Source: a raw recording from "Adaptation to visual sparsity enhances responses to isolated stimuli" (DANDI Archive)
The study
The authors image genetically targeted neurons of the motion-vision pathways in the optic lobe of living, head-fixed Drosophila viewing light and dark patterns. They ask whether and how these neurons adapt to stimulus sparsity, that is, whether contrast changes are rare and isolated or dense.

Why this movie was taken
It is one of many recordings across ON- and OFF-pathway cell types and was not chosen for what it shows; it may be uneventful. Here Mi1 neurons (ON-pathway medulla cells) express GCaMP6f (UAS-GC6f, R19F01; brighter = more calcium) in a female aged 2-7 days. One plane, 930 nm excitation. Top: fluorescence. Bottom: change from each pixel's clip median (grey none, white brighter, black dimmer). First minute of a 6 min recording, 0-59.69 s, 195 frames, each averaging 4 raw frames at a stated 13 frames/s (the file also carries a conflicting rate of 3). Stimulus identity and times, spatial scale and orientation are not recorded. Background was subtracted and the images smoothed; large alignment jumps were undone in 59 raw frames. Remaining whole-image jumps are not neural activity; paired black and white edges may be tissue motion, speckle is photon noise and faint stripes may be stray stimulus light. Bleaching was not corrected.

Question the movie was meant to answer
Does Mi1 calcium change during visual stimulation, and if so when, where and in which direction?

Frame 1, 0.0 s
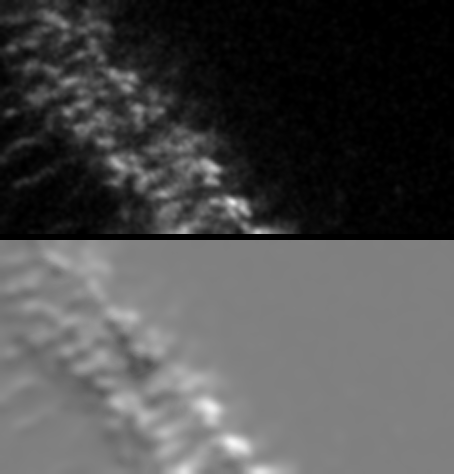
Mi1 neurons carry brightness-increase signals through the fly's medulla, roughly one cell per column, so neighbouring cells view neighbouring points in space. From other work, light inhibits photoreceptor-driven L1, which releases less glutamate; glutamate-gated chloride channels then close and Mi1 depolarises. This is not the only route: GABA-gated chloride channels contribute, and neurons after L1 keep their responses when they alone lose the glutamate-gated channel (PMC6845231). Calcium then enters through voltage-gated channels, and Mi1 drives its partners, including the direction-selective T4 cells in layer M10. Mi1 arbors swell mainly in layers M1, M5 and M9/10. The experiment asks whether these responses depend on how densely contrast changes arrive.

Here the Mi1 arbors form a slanting band of clustered varicosities, with fainter neurites leaving one side, probably the axon shafts linking layers. The band is probably one arbor layer cut across many columns, but the frame cannot say which. The terminals are already visible at rest or under an unknown stimulus, and GCaMP6f signal is uneven among them. Much of the band lies above its clip median, most strongly in a few terminals along the edge away from the neurites. Dark strips beside the bright ones suggest tissue displaced from its usual position, and bleaching would also favour a bright start, so this frame alone does not show a calcium response.

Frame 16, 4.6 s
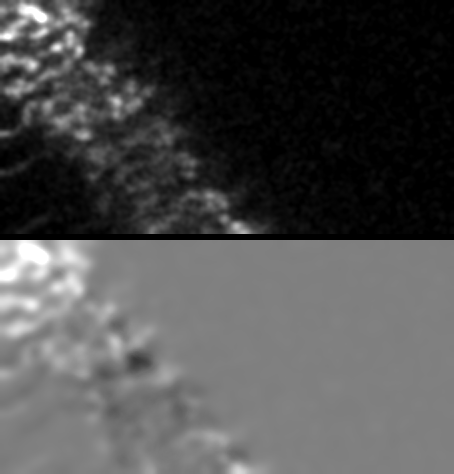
Mi1 cells at one end of the band undergo a large calcium rise, about fourfold, while their neighbours farther along gain little. The end varicosities begin to brighten at 4.3 s and are near their peak by 4.6 s. The next columns along rise too, but less than twofold, and are already fading at 4.6 s. The arbors also shift along the band during this step, but the gain remains when the same varicosities are compared, and displacement alone should leave paired bright and dark edges. Because Mi1 columns map visual space, a brightness increase over one part of the eye's view would produce such a patch, probably through relief of L1's glutamatergic inhibition; without stimulus times that remains a guess.

Earlier, most of the array brightened slightly at 0.3 s, strongest toward the opposite end, then faded over the next two seconds. That rise and uneven fall makes bleaching a less likely explanation for the bright start; an earlier calcium response subsiding fits better.

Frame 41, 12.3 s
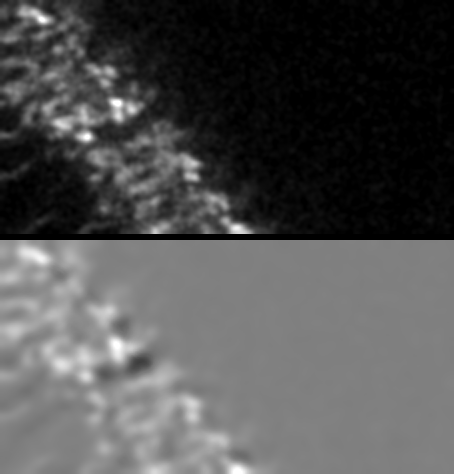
Calcium in this Mi1 array rises and falls in a steady rhythm, about once every 2 s, rather than moving from one group of columns to another. The end columns peak near 4.9, 6.8, 8.9 and 11.1 s, lose roughly half their signal or more between peaks, and are climbing again at 12.3 s. The adjacent group and the columns farther along pulse in the same rhythm but less strongly. They peak about 0.3 to 0.6 s before the end, and the adjacent group fades while the end is still high, so at 12.3 s it is at its crest as the end is only partway up.

A light that brightens or drifts past about every 2 s would drive such pulses, relieving L1's inhibition each time. The fading between pulses fits other work in which Mi1 responses are band-pass, decaying after their onset (PMC7069908). The lag between groups could mean that light reaches them at slightly different times, or that their responses differ in speed. Most of these frames show the tissue displaced along the band, which leaves fixed dark patches among the varicosities; those patches are not falling calcium. The blurred arbors near 5.5 to 5.8 s make that one trough partly a focus effect.

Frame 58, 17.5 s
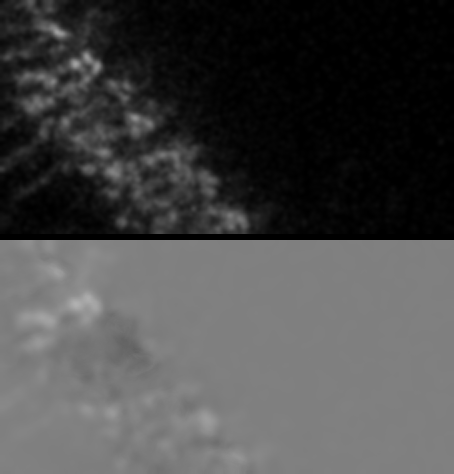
The 2 s rhythm of Mi1 calcium continues for three more pulses, making seven since 4.3 s, and the array then falls quiet. The end columns peak near 12.9, 14.8 and 16.9 s. In each cycle the adjacent group and the farther columns rise first, peaking near 12.3, 14.2 to 14.5 and 16.3 s, and the adjacent group is already dimming as the end becomes brightest. This lag makes the groups look as though they take turns, but all of them rise and fall once per cycle, so they share one rhythm with different timing and strength.

The tissue jumps along the band between 16.0 and 16.3 s, yet the last pulse arrives on schedule, which favours calcium over movement. By 17.5 s every group has dropped, the adjacent group to or below its median, as L1's inhibition probably returns and pumps clear calcium. Such a regular rhythm strongly suggests a periodic visual stimulus, although its timing is not recorded. The end's peaks are about a quarter smaller than at the start, while the adjacent group's are not. That could be local adaptation, but focus or position differs between early and late pulses.

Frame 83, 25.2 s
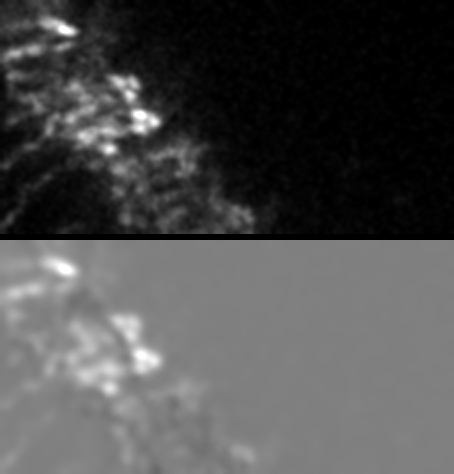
The 2 s rhythm stops in the end columns, and one block of Mi1 columns beside them now holds high calcium instead. This block, the adjacent group of the earlier pulses, is below its median at 17.5 s, climbs from 18.2 s and has about doubled by 20.0 s. It then stays high in every frame through 25.2 s, sagging only slightly around 23 to 24.6 s. The tissue jumps along the band at 17.8 and again at 21.5 s, and the block is bright in both positions after its rise, so displacement does not explain it. Its large terminals on the edge away from the neurites share the rise.

Probably that patch of visual space was brightened repeatedly or faster than GCaMP6f can separate, because in other work Mi1 responses to steady light decay (PMC7069908). Columns farther along never match this rise and fade somewhat after 22.8 s, so the activation is local. In the end group, an elongated outermost terminal dims by 24.0 s and is bright again at 25.2 s, with its neighbours beginning to follow, while the block stays high. The neurites brighten in that step as well, from calcium or a slight focus change.

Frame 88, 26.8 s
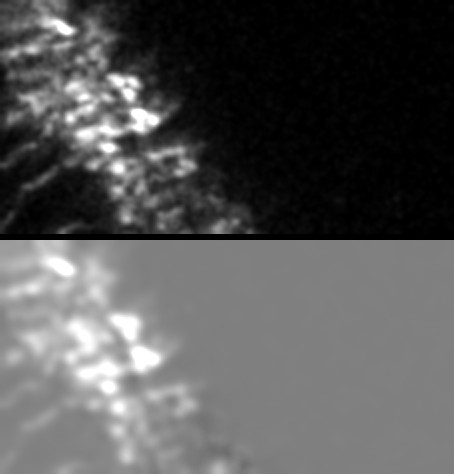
A calcium rise that starts in the end columns spreads into the persistently active block, whose own signal first sags and then surges. The elongated end terminal stays very bright from 25.2 s, and the rest of the end strengthens to its peak at 26.5 to 26.8 s. Meanwhile the block's varicosities dim between 25.2 and 26.2 s, then nearly double by 26.8 s, rising first on the side toward the end. This supports repeated depolarisations, with calcium clearance between them, over one unbroken response; probably a new brightness increase released these cells from L1's inhibition after it had reached the end's part of visual space.

By 26.8 s the rise just enters the nearest columns farther along, especially on the neurite side, while the opposite end gains nothing. The neurites strengthen to about twice their 25.2 s level at 26.2 to 26.5 s, as the nearby arbors begin to respond, perhaps with calcium in the axon shafts. The tissue drifts sideways during these frames, but the same arbors stay recognisable and in focus, so a real calcium rise is the better explanation.

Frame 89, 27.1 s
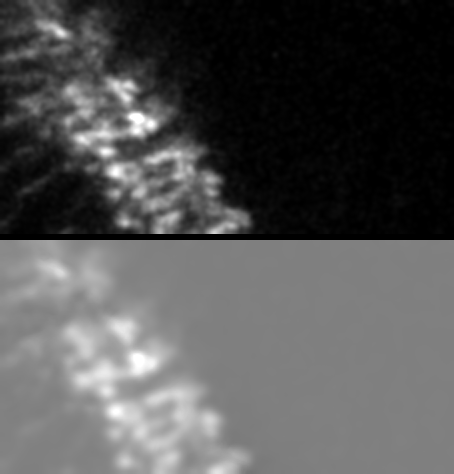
Mi1 calcium now rises in the columns farther along, so the response is travelling along the array from the end through the block and onward. In this single step of about 0.3 s the farther columns gain more than half again and the opposite end nearly doubles. Behind them the end columns lose over a third of their signal and the block has begun to fall, although its large edge terminals are still near their peak. A bright feature crossing visual space would depolarise successive columns in this order, and L1's returning inhibition would let calcium clear behind it. The speed suits GCaMP6f.

The neurites fade with the end and block. The whole tissue slides back a little in this step, yet the same varicosities can be matched one to one and they change in opposite directions in different columns. A tilt or depth shift is therefore a weaker explanation than a neural sequence.

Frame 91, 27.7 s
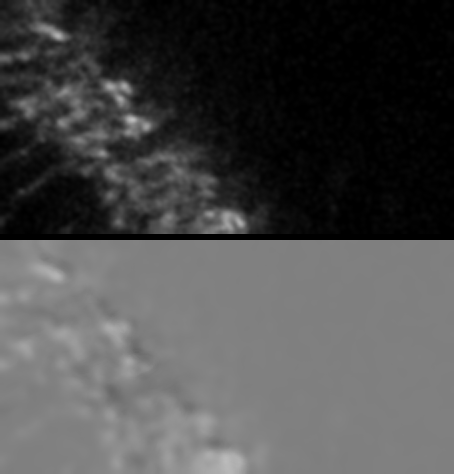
The calcium wave reaches the opposite end of the Mi1 array and dies away, completing a crossing that takes about a second. The outermost terminals of the opposite end surge at 27.4 s, when the farther columns have already begun to fall, and remain the brightest part of the array at 27.7 s while fading. The block falls sharply at 27.4 s and is close to its median at 27.7 s, ending a high state that had lasted since about 19 s. The columns where the wave began have settled to a modest excess.

Calcium therefore peaks in the original end at 26.5 to 26.8 s, in the block at 26.8 s, in the farther columns at 27.1 s and at the opposite end at 27.4 s. Probably a bright feature sweeps across this patch of visual space, relieving L1's inhibition column by column, with channels closing and pumps clearing calcium behind it at a rate GCaMP6f can follow. A slight drift toward the neurite side leaves dark outer edges but does not reorder these peaks.

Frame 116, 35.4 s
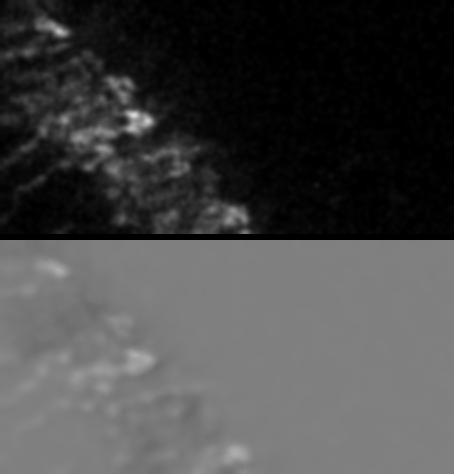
Most Mi1 cells settle into a low-calcium state after the wave at 27.7 s, and only small, local activity returns. The formerly persistent block is near its median from 28.6 s, with brief brightening of about a third around 32.6 s that includes its large edge terminal. The opposite end declines to its lowest near 31.7 s and regains a modest excess at 34.8 to 35.4 s. The elongated terminal of the original end is lowest around 32 to 33 s and roughly doubles by 35.1 s while its neighbours stay low.

At 35.1 to 35.4 s the block's large edge terminal and nearby varicosities also rise by about a third, while the columns between the block and the opposite end do not. Brightness increases confined to a few points in visual space could depolarise these cells while L1's glutamate still inhibits their neighbours. All of these changes are far smaller than the wave, and the arbors remain in the same focus. The long quiet could reflect absent local stimulation or sustained darkness; adaptation cannot be inferred.

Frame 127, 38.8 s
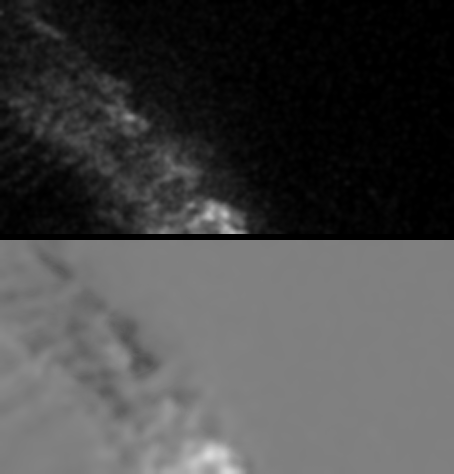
Calcium surges at the opposite end of the Mi1 array after about three seconds of decline. Its terminals fade from 35.4 s to near their median by 37.5 s, then roughly double between 38.5 and 38.8 s. A brightness increase in their part of visual space probably relieves L1's inhibition and opens calcium channels. At 38.8 s the whole tissue moves: arbors smear, neurites vanish, and a dark strip along the edge away from the neurites suggests displacement. Smearing alone should dilute signal, so the broad brightening of this end favours calcium, but a new depth could also reveal brighter arbors.

The block's large edge terminal stays moderately high through 37.8 s and has faded only slightly at 38.2 s, outlasting the opposite end's decline. The columns between them rise slightly at 37.2 to 37.8 s and subside by 38.5 s. With arbors nearly in place, these separate time courses support local calcium regulation rather than refocusing. Because the block's final dimming coincides with the movement, it cannot be read as inhibition.

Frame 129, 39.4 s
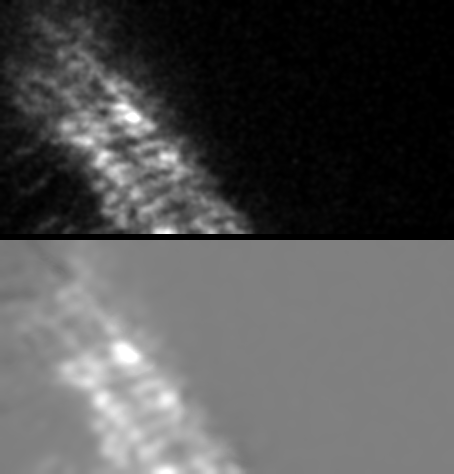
A wave of Mi1 calcium is advancing along the array from the opposite end toward the block, the reverse of the direction taken at 26.8 to 27.4 s. At 39.1 s the opposite end and the farther columns are about three times their quiet level, while the block is at its own and the original end is below it. By 39.4 s the block has risen strongly, the original end is beginning to rise, and the opposite end has lost much of its excess. A bright edge crossing visual space the other way could release successive columns from L1's inhibition in this order, with calcium clearing first where it rose first.

The tissue is moving, so the evidence is uneven. At 39.1 s the arbors are sharp and are the usual ones displaced along the band, which is why bright and dark patches pair beside the block; matched arbor by arbor, the order is clear. At 39.4 s the arbors are blurred, so exact strengths there are unreliable. The fly may also have moved at this moment.

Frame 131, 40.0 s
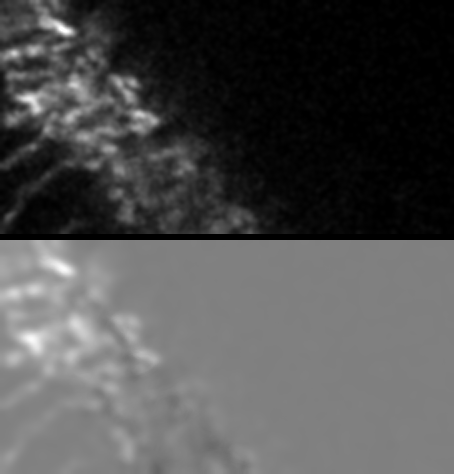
The reverse wave of Mi1 calcium arrives in the original end columns and fades behind itself, completing a crossing of just over a second. The opposite end was first, near 38.8 to 39.1 s. The block peaks at 39.4 to 39.7 s, and the original end is far above its median at 39.7 s and still high at 40.0 s. By then the farther columns and opposite end are close to their median and the block's large edge terminals have faded. Returning L1 inhibition probably closes calcium channels in the columns already passed, while light still depolarises the last.

The tissue returns to its usual position and focus at 39.7 s, with the same arbors as before the movement, so this end's strong signal is not simply a new depth. The neurites reach more than twice their level before the movement and remain strong at 40.0 s as the arbors nearest them fade; perhaps calcium rises in the axon shafts too. Residual drift, shown by a dark seam beside the edge terminals, is small by comparison.

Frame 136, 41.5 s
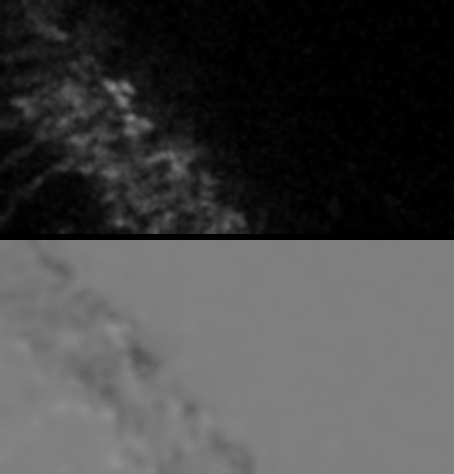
Calcium falls in the original end columns, the group still high at 40.0 s, and within about 1.5 s the array reaches a broad low state. Their varicosities lose well over half their excess by 40.3 s, approach their median by 40.6 to 40.9 s and sink slightly below it by 41.5 s. This fast-then-slow decline fits calcium clearance and GCaMP6f decay after channels close, probably as L1's glutamatergic inhibition returns. The neurites weaken at 40.6 s and partly reappear at 40.9 s while these varicosities stay dim, so focus loss alone cannot explain the fall.

The farther columns, between the block and the opposite end, do the opposite at first: they brighten slightly through 40.6 s, remain a little raised at 40.9 to 41.2 s, then fade. This small rebound after the wave has passed fits a separate local response. The block, including its large edge terminals, simply declines. A slight drift toward the neurite side probably exaggerates the dark outer border.

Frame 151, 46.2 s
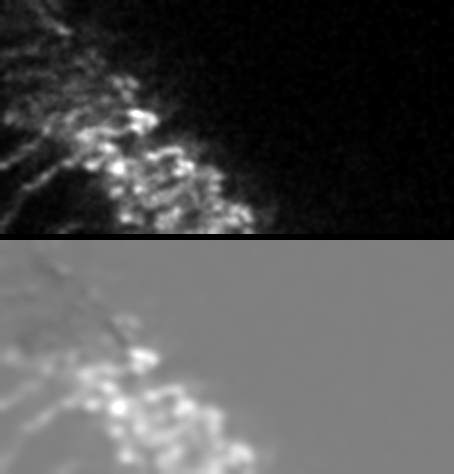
Mi1 calcium surges from the opposite end toward the block after several seconds of quiet, starting another wave. The array stays near or below its median through 44.9 s. The opposite end begins to rise at 45.5 s and is about three times its quiet level by 45.8 s, when the farther columns have gained about half as much and the block little. By 46.2 s the farther columns match it, and the block, including its large edge terminals, has doubled. The original end columns have scarcely changed.

This response is firm: the varicosities keep nearly the same arrangement from 45.5 to 46.2 s, and their gain lacks matching dark edges. A brightness increase probably reached the opposite end's part of visual space first and then moved, relieving L1's inhibition column by column, as at 38.8 to 39.7 s. The neurites more than double as well, perhaps from axonal calcium, though some light may spill from the bright arbors. The rise also argues against bleaching as the cause of the quiet; whether that quiet enhanced the response cannot be judged without stimulus times.

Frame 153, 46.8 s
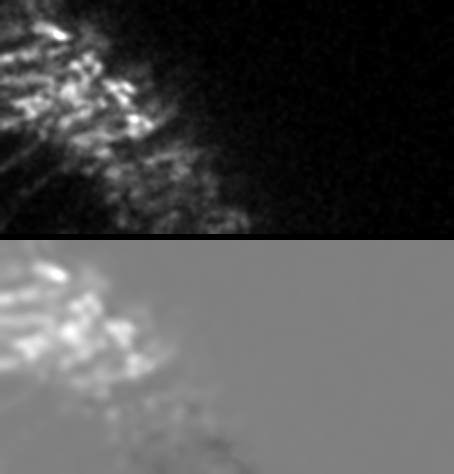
The wave of Mi1 calcium crosses the block and reaches the original end columns, about a second after it began at the opposite end. At 46.5 s the opposite end is already fading while the block and its large edge terminal peak and the original end's varicosities begin to rise. By 46.8 s the opposite end and the farther columns are near their median, the block has started to fall, and the original end, dim at 46.2 s, is more than three times brighter.

Many of the same terminals can be followed with little displacement, so this is clear evidence for a travelling response, in the same direction as at 38.8 to 39.7 s. Probably a bright edge or bar crosses visual space, releasing successive columns from L1's inhibition; behind it, channels close and calcium is cleared at a speed GCaMP6f can follow. The neurites peak at 46.2 s and then fade with the passing of the wave, favouring calcium in the axon shafts at the time their columns respond.

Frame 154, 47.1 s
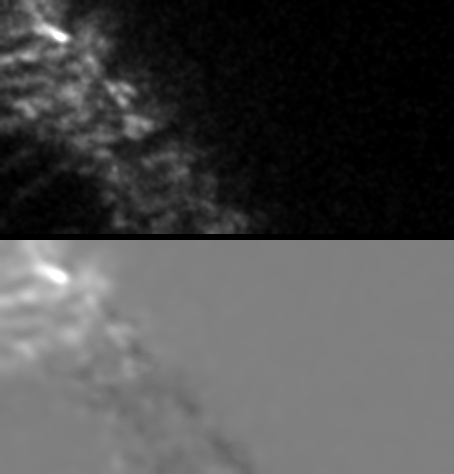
Mi1 calcium begins to fall in the original end columns just 0.3 s after their surge, while it still rises at their outermost margin. Varicosities that were far above their median at 46.8 s lose about a third of their excess or less, and remain well above it. The block's large edge terminals are back near their median, yet the elongated terminal at the margin is brighter still. This fits the tail of the travelling response: probably L1's glutamatergic inhibition returns behind the passing bright feature, calcium channels close and pumps clear calcium, while the last columns are still being depolarised.

The terminals keep nearly the same positions, but their outlines soften and the neurites fade, so slight defocus or movement may exaggerate the fall. Uniform defocus would not brighten the elongated terminal. The farther columns and opposite end stay near or below their medians, with no second response yet.

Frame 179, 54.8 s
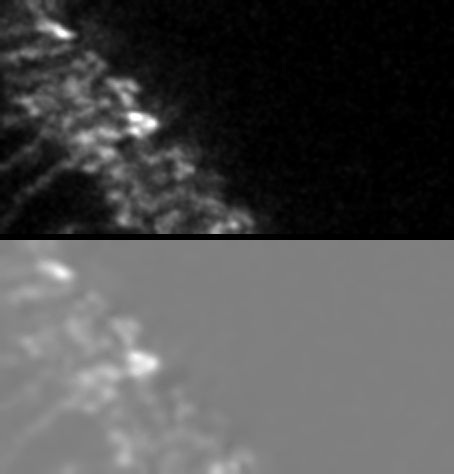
Calcium rises across nearly the whole Mi1 array over about a second, reaching 54.8 s with no clear order between columns, unlike the wave around 46.5 s. That wave has ended by 48.0 s, and most columns stay low from 48.3 to 49.8 s. The original end recovers first, from 49.5 s, and the block with its large edge terminal follows from 50.2 s, reaching about half again its quiet level at 52.3 s. The farther columns and opposite end stay at or below theirs, and most of the excess subsides by 53.5 s.

The broad rise then builds from 53.8 s. The elongated end terminal leads, and by 54.5 to 54.8 s the end, block, opposite end and neurites are all raised, the farther columns least. The arbors hold their positions throughout, favouring calcium entry over movement. Probably widespread brightening relieves L1's inhibition in many columns together; a change in behavioural state is another possibility. The recovery again argues against bleaching as the cause of the quiet.

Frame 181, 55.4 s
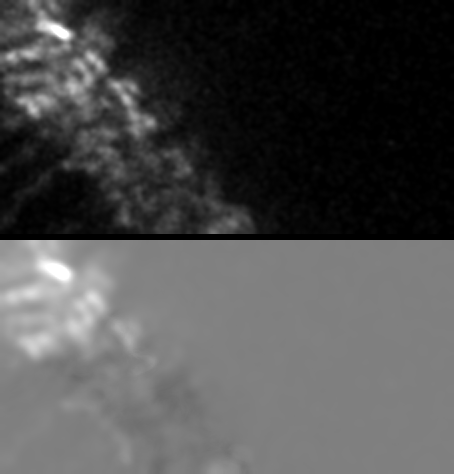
Mi1 calcium climbs steeply in the original end columns while falling across the rest of the array. At 55.1 s the block's large edge terminal and the arbors on its neurite side are already fading, and the end changes little except for its elongated outer terminal, which keeps rising. By 55.4 s the end's varicosities are far above their median and the elongated terminal is brighter still, while the edge terminal returns near its median, the opposite end keeps only a small excess and the farther columns sink to or below theirs.

Probably the broad brightness increase has passed, so L1's glutamatergic inhibition returns in most columns, while a separate bright feature reaches the end's part of visual space. The sequence differs from the waves that travelled toward this end, because no rise moves through the block just before it. Fading neurites and softer arbors in the last step suggest some depth change, which may exaggerate the contrast, although the edge terminal's earlier decline occurred nearly in place.

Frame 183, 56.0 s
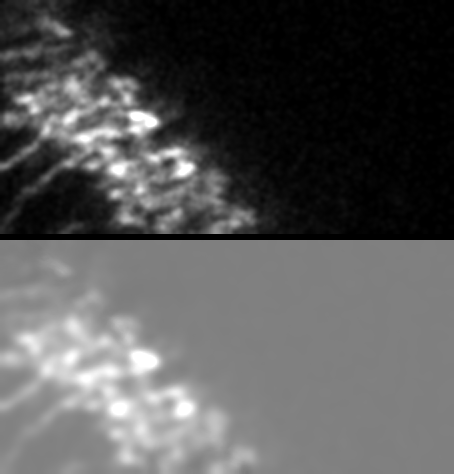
A wave of Mi1 calcium now crosses the array from the original end through the block to the farther columns, opposite to the direction at 45.5 to 47.1 s and the same as at 26.8 to 27.4 s. The elongated outer terminal peaked at 55.4 s and falls first, while at 55.7 s the rest of the end peaks and the block's large edge terminal recovers, with the farther columns barely raised. By 56.0 s the block peaks, the farther columns have more than doubled, the opposite end is moderately raised, and the end has lost much of its excess. The end's rise at 55.4 s was therefore the start of this sweep.

Probably a bright feature moves back through visual space, relieving L1's inhibition column by column. Mi1 can relay either direction; in other work, direction selectivity first arises in T4 (PMC5582866). The axon shafts brighten strongly too, perhaps with calcium, although some light may spill from bright arbors. The edge and outer terminals change oppositely nearly in place, favouring a neural sequence.

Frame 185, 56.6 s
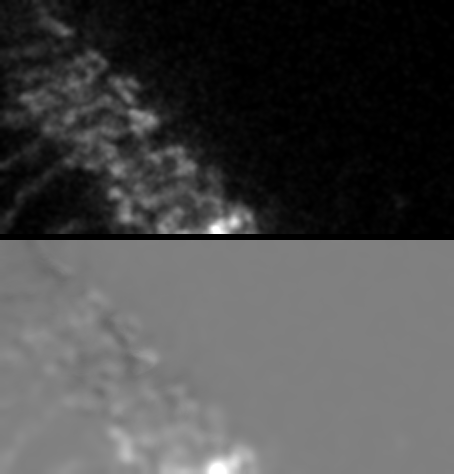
The calcium wave reaches the opposite end of the Mi1 array and then collapses behind itself, completing the sweep that began in the original end columns about a second earlier. By 56.3 s the outermost terminals of the opposite end surge far above their median and varicosities on its neurite side also brighten. The block and its large edge terminal have fallen steeply by then, the original end has nearly settled, and the farther columns are only just past their peak. By 56.6 s the original end and block are close to their median, the farther columns are fading, and high calcium remains mainly in those outermost terminals, which have themselves begun to fall.

The terminals stay almost in place and the neurites are still sharp at 56.3 s, so the opposite changes support a neural sequence. Probably the bright feature leaves most of this patch of visual space, L1's glutamatergic inhibition returns column by column, and pumps clear calcium as channels close. The neurites dim too, fitting falling axonal calcium, but a dark seam beside the edge terminal and softer outlines at 56.6 s suggest slight movement exaggerates the last decline.

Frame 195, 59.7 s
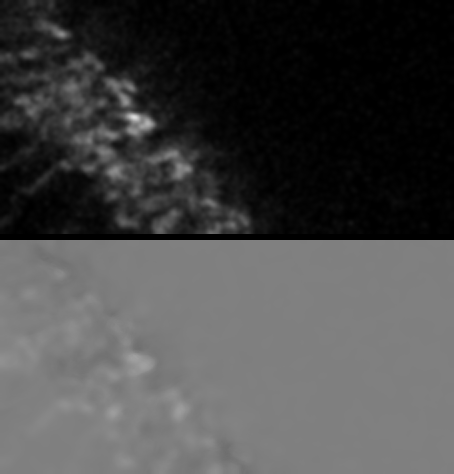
The Mi1 array goes quiet after the sweep, and calcium then rises once more, mainly in the original end columns. The outermost terminals of the opposite end lose nearly all their excess by 57.2 s, completing the sweep, and the original end's elongated terminal sinks below its median through 57.5 s. A drift toward the neurite side, leaving a dark outer border, probably deepens that low.

The end's inner varicosities gain a little by 58.2 s, nearly double by 58.8 s, weaken at 59.1 s and have lost most of the gain by 59.7 s. They hold their places as they fade, and the block's large edge terminal changes little, so a local calcium transient is likely. Probably a bright feature briefly relieves L1's inhibition in that part of visual space. The farther columns recover modestly at 58.5 s and stay slightly raised, while the opposite end stays low, so no new wave follows.

Over this minute, Mi1 calcium pulses rhythmically, holds high in one block, and then sweeps along the columns in both directions. This is what patterned visual drive should produce, but without stimulus times it cannot be assigned to particular stimuli, and adaptation cannot be judged.

